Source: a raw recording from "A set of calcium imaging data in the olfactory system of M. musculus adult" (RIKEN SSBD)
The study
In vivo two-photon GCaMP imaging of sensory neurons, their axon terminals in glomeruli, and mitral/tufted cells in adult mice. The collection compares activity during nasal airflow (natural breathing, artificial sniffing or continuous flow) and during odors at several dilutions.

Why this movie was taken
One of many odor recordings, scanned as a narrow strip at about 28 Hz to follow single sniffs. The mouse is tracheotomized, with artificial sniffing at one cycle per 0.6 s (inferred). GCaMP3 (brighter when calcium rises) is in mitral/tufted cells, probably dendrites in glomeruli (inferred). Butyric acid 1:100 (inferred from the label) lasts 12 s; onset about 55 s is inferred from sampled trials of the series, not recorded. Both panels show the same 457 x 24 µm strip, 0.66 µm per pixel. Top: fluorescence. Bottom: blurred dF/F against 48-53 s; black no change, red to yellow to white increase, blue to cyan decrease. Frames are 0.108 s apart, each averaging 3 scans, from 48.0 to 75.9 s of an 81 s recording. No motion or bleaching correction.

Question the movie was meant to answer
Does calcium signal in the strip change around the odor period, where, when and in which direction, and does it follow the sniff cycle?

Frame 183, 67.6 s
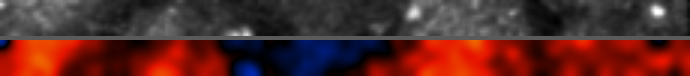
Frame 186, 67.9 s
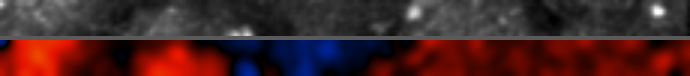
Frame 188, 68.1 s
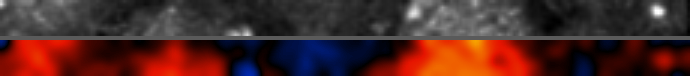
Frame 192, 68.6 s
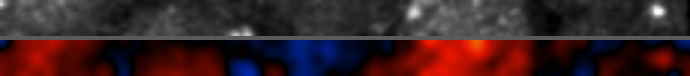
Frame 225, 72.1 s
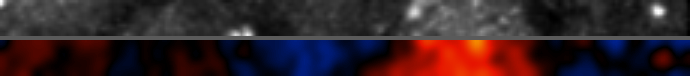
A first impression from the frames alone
One glomerular territory surges at odor end and keeps firing every sniff for about 8 s while its neighbours go quiet. Frames: this patch responds first (55.4-55.5 s) and weakens to low pulses during odor. From 67.6-68.1 s it surges, builds to about 69.4 s and is still pulsing at 75.9 s, at more than twice its plateau height and with a sharp edge at the dark gap. Established: sensory neurons with very sensitive receptors can saturate, adapt or enter depolarization block at high concentration and recover as odor falls. Inference: one high-affinity input could explain the early onset, the weak plateau, the offset surge and the slow tail together. Residual odor, relief of inhibition and a persistent glomerular network state remain alternatives.

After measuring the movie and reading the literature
One smell-map patch surges after odor stops
In one mouse smelling butyric acid, one patch of the olfactory bulb weakens while the odor is on and then, when the odor is apparently switched off, pulses more strongly with every artificial sniff until the recording ends, in all four repeat trials examined; why it does so is untested.

What could not be tested comes first: there is no dilution series, blank trial, odor monitor or sensory-terminal recording of this glomerulus, and all four trials come from one field of one mouse. The observation holds; its cause cannot be settled here.

In 4 of 4 trials a territory about 90 um wide sinks within about two seconds of odor onset to a low sniff-locked plateau, then surges when most other responding territories shut off. In the main movie its mean goes from 0.31 late in odor to 0.82 at 70-73 s; across trials the rise is 2.6-4.0 times, in the same stretch of the strip and nowhere else. Both panels show it, and a simulated sideways shift larger than any measured changes the patch by at most 2%. Averaging three scans per frame cannot create it. The excerpt ends before the tail does, so "about 8 s" is a lower limit. Territory C did not go quiet at offset; it had been below baseline since about 58-59 s.

During odor the patch pulses about 90 degrees ahead of territory E, and it does so after odor too, in 4 of 4 trials; before odor the lead is only 19-42 degrees. The after-pulses thus resemble the odor response made stronger. E's own rhythm is weaker after odor than before, which argues against a rise in airflow.

I favour a sensitive input over-driven at this dilution, recovering as odor falls, then driven by residual odor (about 50%). Several measurements do not help it. The patch leads at onset by only about one frame, no more than its usual lead within a sniff, and one test ties it with A. It never falls below baseline. C does, and loses its rhythm, yet does not rebound by the end. No latency change with fading odor could be resolved. Relief of inhibition is the main rival (about 28%): the surge follows E's decline in 4 of 4, but A falls later than the surge in 2 of 4 and C is never released. A circuit OFF response remains possible.

The phenomenon is known. PMC11633753 describes rapid adaptation in the most sensitive glomerulus at strong odor, with rebound after odor, and traces the adaptation to sensory neurons. Inhibition-shaped output of sensitive glomeruli and cells responding to concentration decrements are also reported. What is left is another odor, a partial plateau, and a sniff-by-sniff record of strength changing while the phase lead is kept. The probable source paper (Iwata et al. 2017) could not be read, and its Figure 5 or S5 may already plot these trials.

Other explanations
1. Relief of inhibition from neighbours, with residual or ongoing drive to P: about 28%. For: P's rise follows E's fall by 0.3-0.8 s in 4/4. Against: A half-falls before P rises in 1/4, ties in 1/4 and falls later in 2/4, so A is not the gate; C stays suppressed in 4/4, so general disinhibition is not enough. E or unseen glomeruli as the gate is not excluded.

2. True circuit OFF response or persistent network state without odor: about 13%. For: mitral/tufted cells signalling concentration decrements exist (PMC6397952). Against: slow fading and retained odor phase do not require it. Not excluded.

3. Airflow or valve change at offset: about 6%. Against: E's sniff modulation after odor (0.09-0.12) is lower than before odor (0.14-0.16) in 4/4. A blank trial is needed.

4. Motion, focus or bleed-through from another layer: about 3%. Against: a simulated shift of 3 display pixels changes P by at most 2%; same territory in 4/4. Movement in depth was not measured.

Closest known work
PMC11633753 (opened), the nearest. Same: at strong odor the most sensitive glomerulus adapts rapidly in mitral/tufted dendrites, then rebounds after odor; the rapid adaptation is also present in sensory nerve terminals, survives blockers of presynaptic feedback inhibition, and is explained by depolarization block in a model. Differs: ethyl tiglate with a concentration series; activity falls to or below baseline; rebound is delayed more at higher strength; at strong odor the primary glomerulus lags others. Here: butyric acid at one dilution, a plateau above baseline, a prompt rebound, and an early onset. Left as new: the sniff-by-sniff record of strength changing while the odor-time phase lead is kept.

PMC11908152 (opened at passages): sensitive glomeruli have output that rises then falls with concentration, explained by inhibition; supports rival 1. Offset surge not seen in the passages read.

PMC6397952 (opened at passages): mitral/tufted cells responding to decreases in concentration on single sniffs.

PMC8059884 (opened at passages): glutamate input and mitral/tufted output match across adapting and suppressive responses, and some inputs outlast odor; favours an input origin.

PMC3578271 (opened at passages): OFF responses in juxtaglomerular neurons; a different cell class.

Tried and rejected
Lateral motion: landmark shifts at most about 1.4 display pixels, and a simulated 3-pixel shift changes P by at most 2%. Noise: baseline null. Display scaling: gray and color panels agree. Averaging and excerpting: each frame averages 3 scans (0.108 s), which blurs pulses and limits the onset lead to about one frame but cannot create a lasting rise in one territory; the excerpt ends at 75.9 s and hides the end of the tail and any late rebound in C. Plain return of the pre-odor airflow rhythm: phase after odor matches that during odor; the pre-odor pulses are small and may include light from surroundings, so their phase is less secure. Gating by A: rejected by trial order.

Against my reading: onset lead is small and tied in one trial by 5 SD; P never falls below baseline; C looks more blocked yet does not rebound; no reliable latency lengthening in the tail.

